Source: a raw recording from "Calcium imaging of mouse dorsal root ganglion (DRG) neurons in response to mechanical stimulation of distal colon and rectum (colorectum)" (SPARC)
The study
The authors image mouse dorsal root ganglia (DRG) kept ex vivo with the colorectum attached, to characterise how colorectal sensory neurons respond to mechanical and chemical stimuli and where they lie in the ganglia.

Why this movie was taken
It is one of many recordings made across ganglia, mice and stimuli, not selected for its content, and may be uneventful. It shows the L1 ganglion of a 23-week male (zymosan group; not explained). VGLUT2 neurons express GCaMP6f (brighter when calcium rises); only a small share of a ganglion's neurons serve the colon. The stimulus, read from the file name, is probably graded colorectal distension (15 to 60 mmHg); onset times are not recorded. Top: widefield fluorescence, reduced in size. Bottom: same field, aligned, each spot's rise over its baseline relative to its surroundings (black none, white 4%), lightly smoothed in space and time. It hides field-wide changes; focus shifts, movement or debris can light it up, and rings or crescents when tissue shifts are probably dust. 175 frames, one in 12 kept, span about 35 s (about 0.2 s apart, timed from this mouse's other recordings); brief events can be missed. Scale unknown.

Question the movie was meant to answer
Do any neurons in this ganglion change calcium during the recording, and if so where and when?

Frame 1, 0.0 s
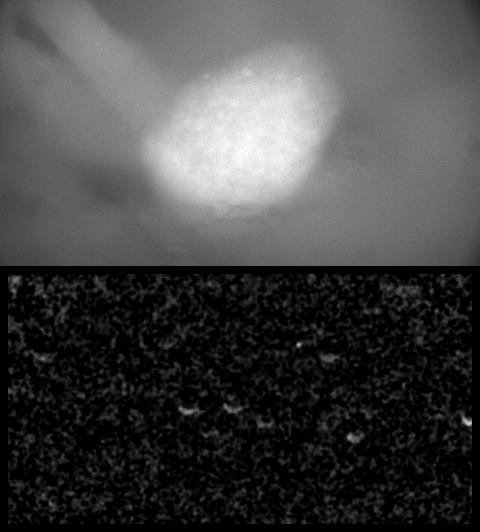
The L1 ganglion holds the cell bodies of pseudounipolar sensory neurons, each wrapped by satellite glia and sending one axon branch to the periphery and one to the spinal cord. Those serving the colorectum reach it through the splanchnic nerves. When distension stretches the gut wall, mechanically gated channels in their endings depolarise the axon. Spikes that invade the soma open voltage-gated calcium channels, so GCaMP6f in these VGLUT2 neurons should brighten within a fraction of a second and fade over about a second or more once firing stops. Graded pressure would recruit low-threshold afferents first, and only a few cells should answer.

At present the ganglion gives a dense resting GCaMP6f glow, with a paler trunk, probably its root or nerve, leaving at one end. Overlapping somata blur together, and only a few stand out near the upper margin. One of these small spots coincides with a weak point of relative rise, which could be a calcium-active neuron or a bright spot that has shifted slightly. The crescents lie both inside and outside the ganglion with a similar shape, so they are probably dust displaced against the tissue. No neuron is convincingly active yet, and whether distension has begun is unknown.

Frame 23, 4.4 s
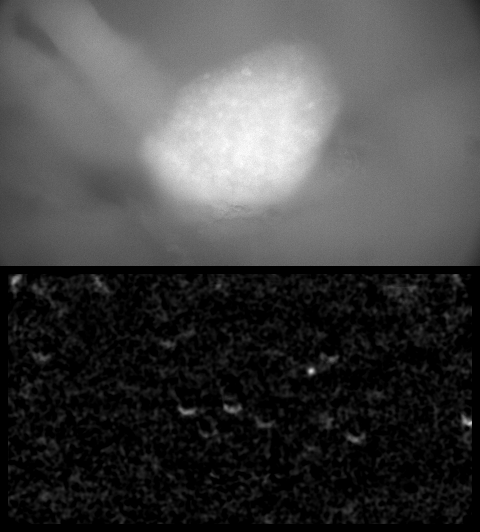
One neuron near the ganglion's edge, on the side away from the trunk, raises its calcium. Its soma starts to brighten by about 0.4 s, climbs gradually to a plateau at 2.2 s and stays bright to 4.4 s with small undulations, visible in the fluorescence itself as well as in the relative rise. A climb lasting nearly two seconds and a held plateau suggest ongoing spikes adding calcium faster than it is cleared, since GCaMP6f should fade within a second or so of a short burst. The dust crescents hold still, so movement is not the cause. A slowly adapting afferent would do this, but with no sign of a stimulus spontaneous firing fits at least as well.

The small soma at the upper margin halves its signal by 0.6 s, briefly rebounds at about 2.6 s and then fades, so it is a neuron ending a transient rather than a displaced spot. A small soma in the upper half, nearer the trunk, gives two short transients, a weak one at 2.0 s and a clearer one at 3.4 s. A pinpoint low in the ganglion is weakly raised until about 1.4 s. Several cells therefore fire independently while the tissue is at rest.

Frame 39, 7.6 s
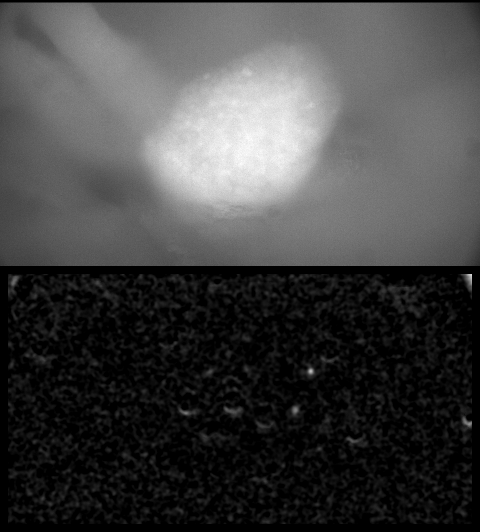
The first neuron peaks as the tissue is about to move, and a second neuron joins as the movement begins. The first keeps its calcium high, climbs again from about 6.2 s to its maximum at 6.8-7.0 s, then loses nearly half its signal by 7.6 s, as expected when firing slows and calcium is cleared. It was active well before the shift, so the shift did not evoke it.

The second neuron lies deeper in the ganglion on the same side. It is first detectable at about 7.0 s, is distinct by 7.4 s and stays up at 7.6 s as a compact soma-like spot.

From about 6.8 s the dust crescents weaken and the field's edge moves. Another distension recording of this ganglion shifts in four growing steps, while its shear recording barely moves, and earlier work in this kind of preparation used 5 s steps of 15, 30, 45 and 60 mmHg [PMC6513768]. The shift is therefore probably the first pressure step, transmitted through the attached colon. The second neuron could be a low-threshold afferent, but the match rests on one event and the same cell also fires in the shear recording. Other somata change little.

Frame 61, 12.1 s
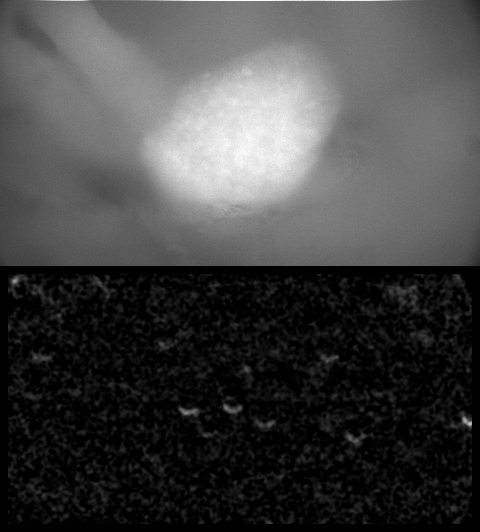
Calcium returns to baseline in both neurons on the side away from the trunk while the tissue is still held displaced, probably by the first pressure step. The first is dim at 8.4 s and almost gone by 9.1 s. The second peaks at about 8.0 s, halves by 9.1 s and is lost by 9.9 s. Their staggered fading with little change in the crescents fits calcium clearance rather than movement. If the second cell answered the step, it adapted within about two seconds.

Two neurons in the upper ganglion, nearer the trunk, are active in turn. The smaller one, which had already fired at 3.4 s, stays raised from about 7.8 to 9.1 s and fires again at 9.9 s. Firing before the step as well as during it suggests intrinsic activity, and the same cell is active in the shear recording. The other rises from 9.1 s, peaks around 9.9 s, falls by 11.3 s and shows a second, weaker rise that is still present at 12.1 s.

At about 11.5 s the crescents strengthen again as the tissue returns to its starting position, which probably marks release of the pressure. No new soma responds strongly to that release.

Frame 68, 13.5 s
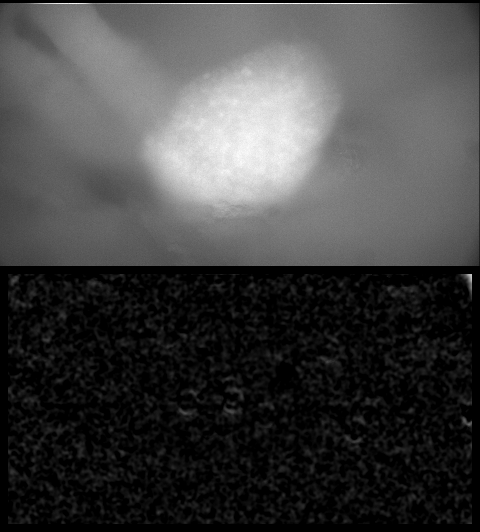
The ganglion is in a quiet spell: no neuron starts a convincing calcium rise between 12.1 and 13.5 s. The upper-half neuron nearer the trunk finishes its second, weaker transient, fading within the first half second as calcium is cleared. The two neurons on the side away from the trunk stay at baseline, so their earlier firing has not resumed.

A compact patch in the upper ganglion, away from the trunk, has stayed dark against its surroundings since about 7.8 s and remains so. It was mildly bright until about 6 s, and the fluorescence there has fallen by roughly 1% relative to neighbouring tissue. The darkness persisted while the tissue was held displaced and after it returned to rest at 11.5 s, so focus alone explains it poorly. A soma whose tonic firing has stopped, letting resting calcium fall, is plausible but unproven.

From about 13.1 s the dust crescents weaken and begin to reverse while the field's edge moves. This is a second displacement in the same direction as the one at 6.8 s, about 6.4 s after it, so it is probably the next pressure step. No soma answers its onset by 13.5 s.

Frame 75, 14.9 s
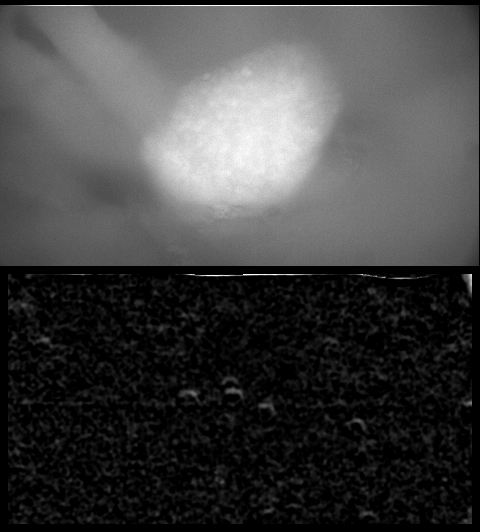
The ganglion stays quiet through the second displacement: no soma starts a convincing calcium rise between 13.5 and 14.9 s, and the two neurons on the side away from the trunk, which fired earlier, remain at baseline. Their silence now exceeds four seconds, far longer than GCaMP6f needs to decay, so they have probably stopped spiking or fire too sparsely to detect. The second neuron rose at the first displacement but not at this one. That is not what a pressure-encoding afferent should do, so its earlier transient was more likely spontaneous or strongly adapting.

The tissue moves farther than before. By 13.7 s the dust crescents flip to their opposite sides and are then held as the field's edge creeps slightly on. A larger, sustained shift fits a higher pressure step transmitted through the attached colon. A compact spot in mid-ganglion resembles an active soma, but it appears in step with crescents outside the ganglion, so it is probably dust too.

The dark patch in the upper ganglion keeps its low signal throughout. It neither brightens nor shifts with the tissue, which suits a soma with lowered resting calcium better than a passing focus change.

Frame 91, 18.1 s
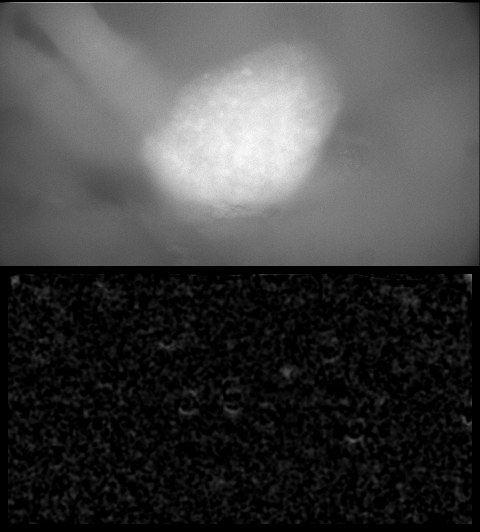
One neuron in the upper ganglion, on the side away from the trunk, raises its calcium, ending the quiet spell. Its site was darker than its surroundings until about 16.5 s, turns positive at about 16.9 s, is visible by 17.1 s and is compact and clearer at 18.1 s. The rise starts while the dust crescents hold still and survives their reversal at 18.1 s, so movement explains it poorly. The build-up over about a second suggests repeated spiking, with each spike adding calcium before the last has cleared.

The gain is about 1.6% from the dark state but only about 0.5% above the level before 6 s. The neuron may therefore be resuming tonic firing after a pause of some nine seconds, rather than starting a new response. It begins more than three seconds into the second displacement, so it does not follow that step's onset, although a slowly recruited response is not excluded.

At about 18.0 s the tissue starts back toward its starting position, probably as pressure is released after a step of nearly five seconds. The mid-ganglion spot vanishes with this return, supporting dust. Other somata show no lasting rise.

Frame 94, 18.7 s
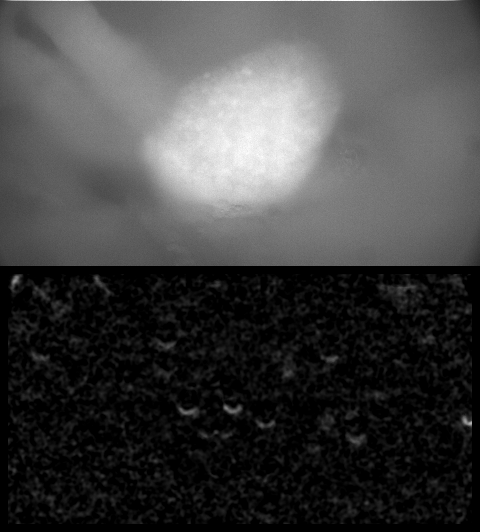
The upper-ganglion neuron holds its weak calcium rise. Its spot varies slightly between 18.1 and 18.7 s but stays in place, and the fluorescence at its site does not fall, so there is no good evidence that spiking has slowed. Sparse, continuing spikes would keep calcium at this low plateau, with entry roughly matching extrusion.

The larger change is mechanical. The dust crescents strengthen together by 18.3 s on the sides they occupied at the start, inside and outside the ganglion alike, and then hold. The tissue has thus returned to its resting position after the second displacement, probably because colorectal pressure was released. Faint signals along the trunk and in surrounding tissue reappear with that return and report position, not calcium. A faint patch at the ganglion's lower margin, away from the trunk, appears at 18.5 s, after the return; a displaced tissue edge explains it better than a firing neuron.

The neuron's spot persists across the change of position, which argues against a displaced particle. No other soma responds convincingly, so the release brings no visible recruitment.

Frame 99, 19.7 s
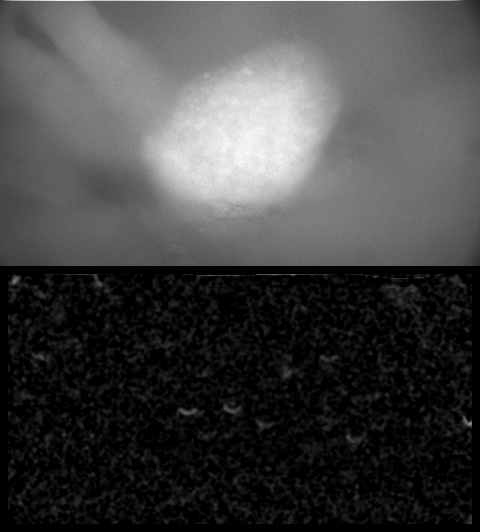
The upper-ganglion neuron probably keeps its calcium slightly raised. Its faint, soma-sized spot stays in place from 18.7 to 19.7 s with only small flicker, and the level barely changes. A rise lasting more than 2.5 s since about 17 s outlives what GCaMP6f would show after one brief burst. Sparse, continuing spikes could hold this low plateau, with calcium entry roughly matching extrusion. Its spot is a little broader than those of the brighter responders, so the soma probably lies slightly out of focus, which would also explain why it is not distinct in the fluorescence itself.

The tissue rests at its starting position until 19.5 s. By 19.7 s the dust crescents weaken together and the field's edge moves, the first sign of a third displacement, about 6.5 s after the second began. The neuron's spot survives the start of this movement, whereas the patch at the lower margin fades out, which supports a tissue-edge origin for the patch. No other soma starts a convincing rise, and the two earlier responders remain quiet between the displacements.

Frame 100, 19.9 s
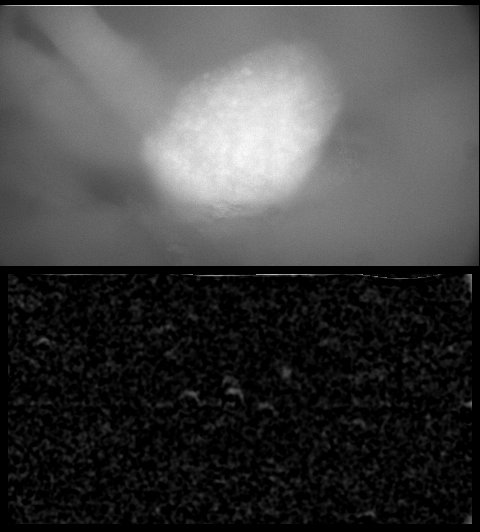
The upper-ganglion neuron keeps its slight calcium elevation while the tissue around it moves, which strengthens the case that its signal comes from the cell. Between 19.7 and 19.9 s the dust crescents flip to their opposite sides, inside and outside the ganglion alike, as a third displacement gets under way in the same direction as the earlier two. The neuron's spot neither flips nor turns into a crescent: it stays in place, about as bright and slightly more compact. A displaced particle should have reversed with the others. The rise is now nearly 3 s old, which fits sparse, continuing spikes that replace calcium as it is extruded. It was under way before this displacement, so the movement did not trigger it.

The regular return of these shifts, with about 6.5 s between onsets, suits programmed pressure steps in the colon better than irregular perfusion drift. A faint mark in mid-ganglion appears beside a flipped crescent and is probably part of the same dust artefact. No other soma starts a convincing rise, and the two earlier responders stay quiet, so the onset of this step brings no visible recruitment.

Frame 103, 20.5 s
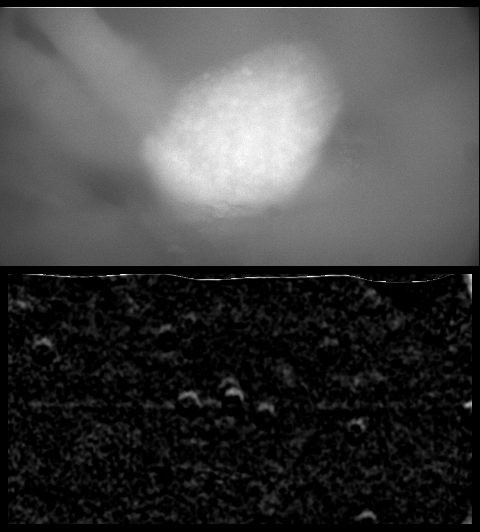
The upper-ganglion neuron holds its slight calcium rise. Its spot is compact at 19.9 s and looks more ragged by 20.3-20.5 s, but its level falls by no more than about a tenth, within its usual flicker. Spiking has therefore probably not stopped. The plateau has lasted over 3 s, so this cell behaves like one firing tonically at a low rate, with pumps and exchangers extruding calcium about as fast as it enters.

The tissue moves further in the same direction, with the dust crescents strengthening together by 20.1 s and then nearly holding. The displacement already exceeds the previous one, as expected if the colon is now held at a higher pressure that pulls harder on the attached nerve. The ragged look of the spot probably comes from this shift.

No other soma starts a convincing rise, and the two earlier responders stay at baseline. An afferent encoding distension should answer a larger step more strongly, so the silence of the neuron that rose at the first displacement again weighs against a simple pressure response in that cell.

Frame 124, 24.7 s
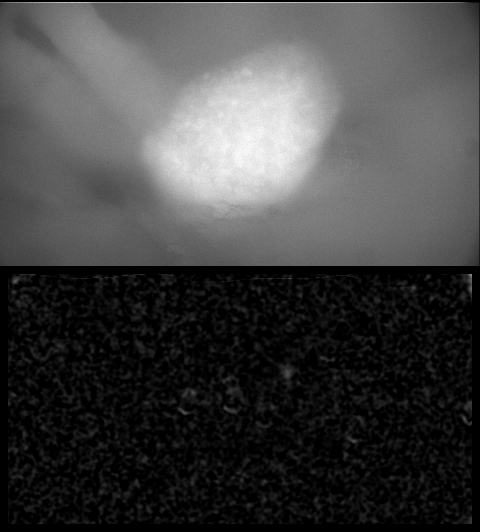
The upper-ganglion neuron keeps its calcium raised throughout. Its level dips slightly around 21.7-22.1 s, recovers, and shows small peaks at about 23.3 and 24.5 s before standing out as a compact spot at 24.7 s. A wavering elevation spanning more than seven seconds fits irregular, low-rate spiking that tops up calcium before it is fully cleared. The spot looks smeared for much of the interval because displaced tissue texture surrounds it; the fluorescence at the site changes little. The soma is still not distinct in the fluorescence itself.

The tissue is held displaced until about 24.4 s, with the field's edge creeping slightly farther, then returns to near its starting position by 24.7 s, when the dust crescents collapse and weakly reverse. This third hold lasted nearly five seconds, the length expected of a programmed pressure step. The neuron's spot survives the return too, so dust is unlikely, and its level follows neither the hold nor the release. No other soma starts a convincing rise, and the two earlier responders stay quiet, so a pressure probably well above the first step visibly recruits no neuron here.

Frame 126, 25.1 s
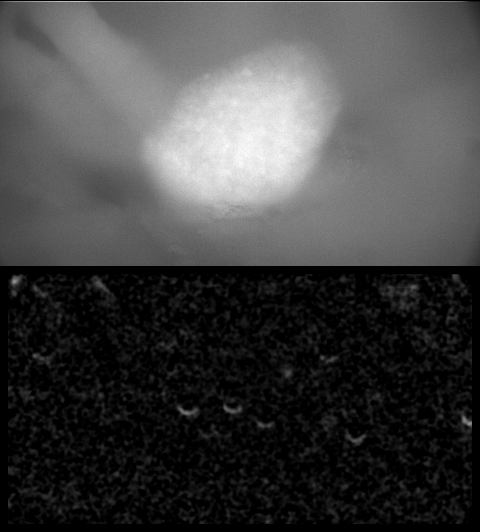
The upper-ganglion neuron probably still holds its weak calcium elevation, now about 8 s after it was first seen. Its soma-sized spot stays in place, perhaps slightly dimmer and smaller by 25.1 s, but the change is no larger than its earlier flicker, so it is not evidence that firing has stopped. Sparse spiking that keeps replacing extruded calcium still fits, and the cell continues through the end of the third displacement as if indifferent to it.

The tissue completes its return to the resting position: the dust crescents strengthen together by 24.9 s on their original sides, then nearly hold, and faint signals appear along the trunk and in tissue outside the ganglion. This is probably the colon relaxing after the pressure is released. A weak patch emerges at the lower margin, away from the trunk, by 25.1 s. As at 18.5 s, it follows the return to rest, so a displaced tissue edge is likelier than a firing neuron. No other soma starts a convincing rise, so release of this step, like the earlier ones, evokes no visible off-response.

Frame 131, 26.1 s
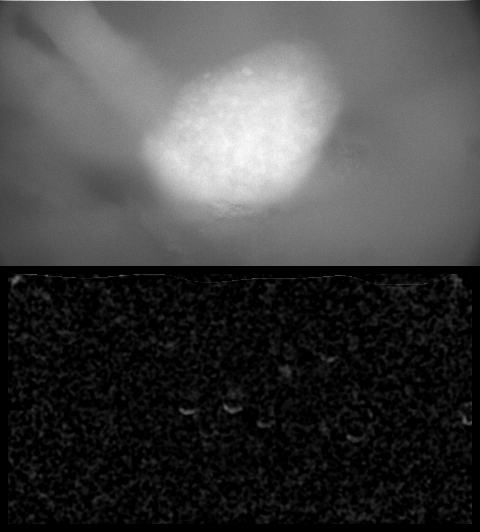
The upper-ganglion neuron probably still holds its slight calcium elevation, now about 9 s after it was first seen. Its spot becomes fainter and more ragged from 25.5 to 25.9 s, then is compact again at 26.1 s. That wavering is no larger than before, so it shows neither a new burst nor an end to firing. Irregular, sparse spiking still fits, although a lasting change in resting fluorescence could look the same.

The tissue stays at its resting position until 25.9 s, then begins a fourth displacement at 26.1 s, when the dust crescents and the signals along the trunk weaken together. The interval since the last onset is again about 6.5 s, so the next pressure step is probably starting. The neuron's spot does not weaken with the crescents, which again argues against dust. The lower-margin patch thins out before this step and is gone by 26.1 s, so it never developed into a convincing transient. A faint smudge in mid-ganglion at 26.1 s adjoins a dust crescent and is probably part of it. The two earlier responders stay quiet, and no other soma is clearly recruited while the tissue is at rest.

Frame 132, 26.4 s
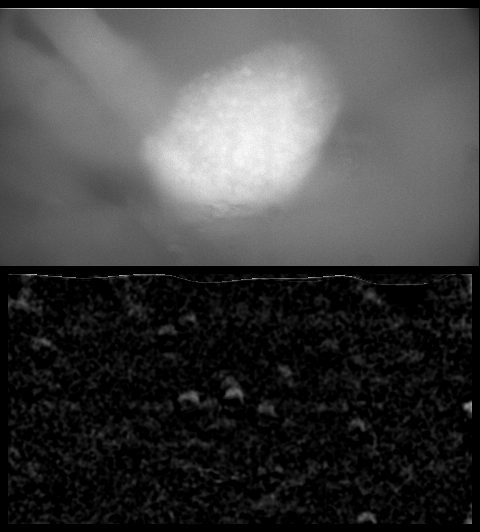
The tissue is being pulled into a fourth displacement, and no neuron is yet convincingly recruited over these 0.3 s. The dust crescents flip together to their opposite sides, inside and outside the ganglion alike, and broaden as the field's edge moves. New faint patches appear at the same time over the trunk and in tissue far from any sensory somata, so they report displacement rather than calcium entry. The movement has the timing and direction of the earlier shifts, so it is probably the next pressure step reaching the ganglion through the attached colon.

A pinpoint low in the ganglion becomes just detectable at 26.4 s. It starts with the step, so on this frame alone it cannot be separated from displaced texture. It lies at the same place as the weak pinpoint seen before 1.4 s, however, when the tissue was still.

The upper-ganglion neuron's spot stays in place without flipping, at about its usual level, so sparse spiking holding calcium slightly raised remains plausible. The mid-ganglion smudge now merges with a flipped, brighter crescent, which supports dust. The two earlier responders remain quiet.

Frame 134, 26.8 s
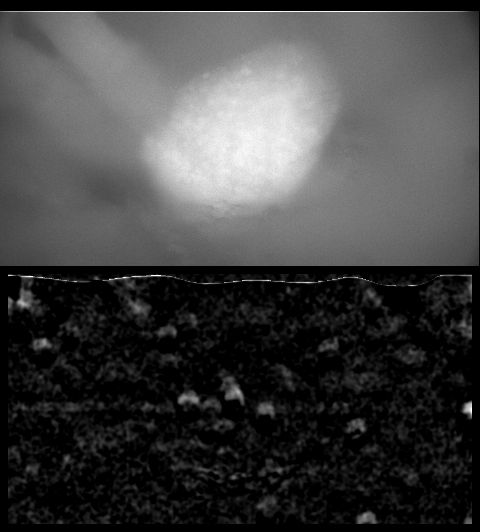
A small neuron low in the ganglion probably raises its calcium as the tissue is pulled farther than before. Its pinpoint, just detectable at 26.4 s, is clear at 26.6 s and brighter at 26.8 s, and the fluorescence at its site gains about 1% on its surroundings. A high-threshold afferent answering the strongest step would behave this way; in other work, high-threshold splanchnic afferents respond to distension above about 40 mmHg [PMC6288476]. Because the rise coincides with the shift, movement could still contribute.

The dust crescents strengthen together, mostly by 26.6 s, as do the patches over the trunk and outside the ganglion, and the displacement now exceeds that of the third step. A cap-shaped mark emerging between the mid-ganglion crescents, and another at the ganglion's upper edge away from the trunk, brighten in the same step, so they are more likely dust than newly recruited neurons.

The upper-ganglion neuron's spot loosens into a streak, but its level hardly falls, so the change of shape reflects the movement and sparse spiking has probably not stopped. The two early responders stay quiet.

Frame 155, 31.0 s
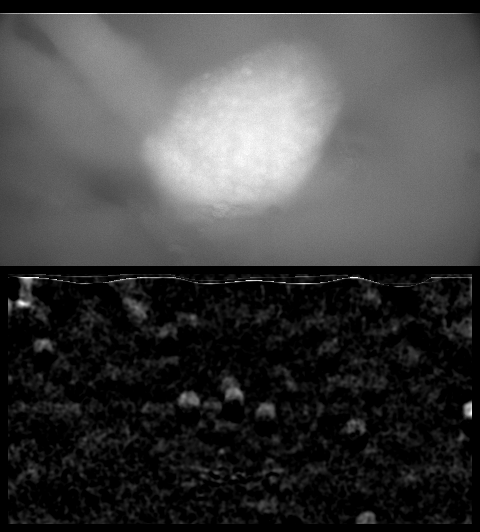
The small neuron low in the ganglion stays active while the tissue is held at its greatest displacement. Its spot peaks at about 27.6 and 29.0 s, falls sharply between them, and gives weaker peaks near 30.0 and 30.8 s. The crescents are almost constant meanwhile, so movement does not explain these repeated transients; separate bursts of spikes, each followed by calcium clearance, do. Its spot is small but about as wide as those of the upper-margin and trunk-side neurons. In two other distension recordings the same site is active mainly in the later, larger steps, and it is silent in the shear recording. It is therefore the best candidate here for a high-threshold distension afferent, although its weak signal before 1.4 s shows that it can also fire unprompted.

The upper-ganglion neuron declines slowly, from its usual level at about 28 s to roughly half by 30.4 s. A fall over seconds is slower than GCaMP6f decay, so its spiking probably becomes gradually sparser. A broad, faint patch begins to appear low in the ganglion, away from the trunk, after about 30 s. By 31.0 s the field's edge starts to move back as pressure is probably released. The two early responders remain at baseline.

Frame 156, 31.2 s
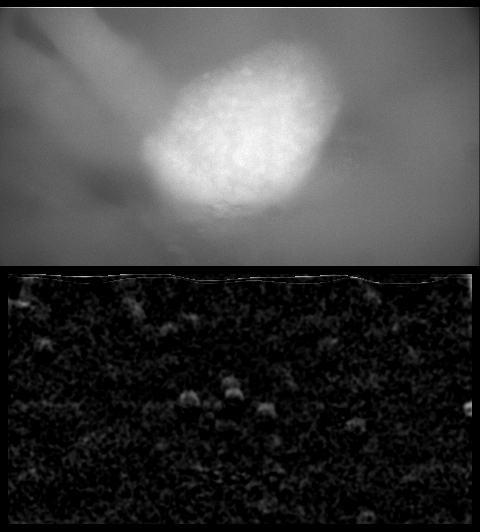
The small neuron low in the ganglion loses calcium as the largest displacement is released. Its signal falls by almost half between 31.0 and 31.2 s, as the dust crescents inside and outside the ganglion dim together and the patches along the trunk fade. An afferent that fires only while the gut wall is strongly stretched should fall silent in this way. However, its transients had already been waxing and waning during the hold, so one more fall at this moment is weak evidence, and the movement itself could contribute. The shared dimming of crescents and trunk reports the tissue moving back, not calcium leaving cells.

The upper-ganglion neuron's site keeps a faint streak while the surrounding artefacts weaken. A small residual calcium elevation is possible, but the streak does not regain its soma-like form, so renewed spiking cannot be claimed. The broad patch low in the ganglion, away from the trunk, is slightly clearer against the quieter background; it is wider than the sharply focused somata, as a deeper cell would be. The two early responders stay at baseline, so the start of release recruits no strong activity.

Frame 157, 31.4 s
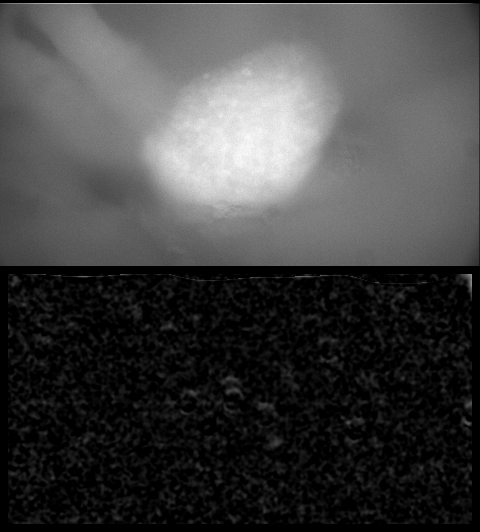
The ganglion returns close to its resting position, and the small neuron low in the ganglion falls silent. The dust crescents collapse together and begin to show weak opposite rims, while the patches along the trunk and in outside tissue largely vanish, probably as the strongest pressure step ends. The low neuron's pinpoint is now within background, so it was active from just after the tissue was displaced until it was released. That match supports a high-threshold distension response, with the reservation that it is a single step.

The release is not accompanied by a strong calcium rise in any soma. The upper-ganglion neuron keeps only a faint smudge at its site, about half its earlier level, so its spiking has probably become sparse rather than ceased altogether.

A broad, faint patch low in the ganglion, away from the trunk, continues to brighten while the crescents fade. It is about twice as wide as the sharply focused somata, so it could be a neuron lying below the focal plane with slightly raised calcium. The same place is raised in the shear recording, which makes a real cell more likely than a passing artefact. The two early responders show no renewed firing.

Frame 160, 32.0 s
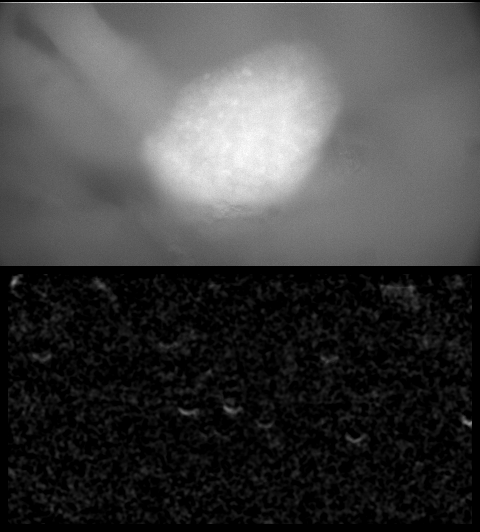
The broad patch low in the ganglion, away from the trunk, dims but does not vanish. It is brightest at about 31.4 s and loses roughly 40% by 32.0 s, remaining above background. It had been building since about 30 s and did not flip with the dust crescents, so it is unlikely to be dust. A deep, slightly defocused neuron firing a few spikes and then clearing calcium would fit, although the tissue was moving and focus may contribute.

The tissue settles back at its resting position, mostly by 31.6 s: the crescents' original rims strengthen together, and patches return over the trunk and outside tissue, where there are no sensory somata. This is probably the relaxed state after the strongest distension. The small neuron low in the ganglion stays at baseline now that the displacement is over, as expected if stretch had been driving it.

The upper-ganglion neuron's site keeps a faint residual signal, so a trace of calcium elevation may persist. The small trunk-side soma is marginally raised by 31.8-32.0 s, too weakly to call a transient. The two early responders stay quiet, and the release evokes no clear firing.

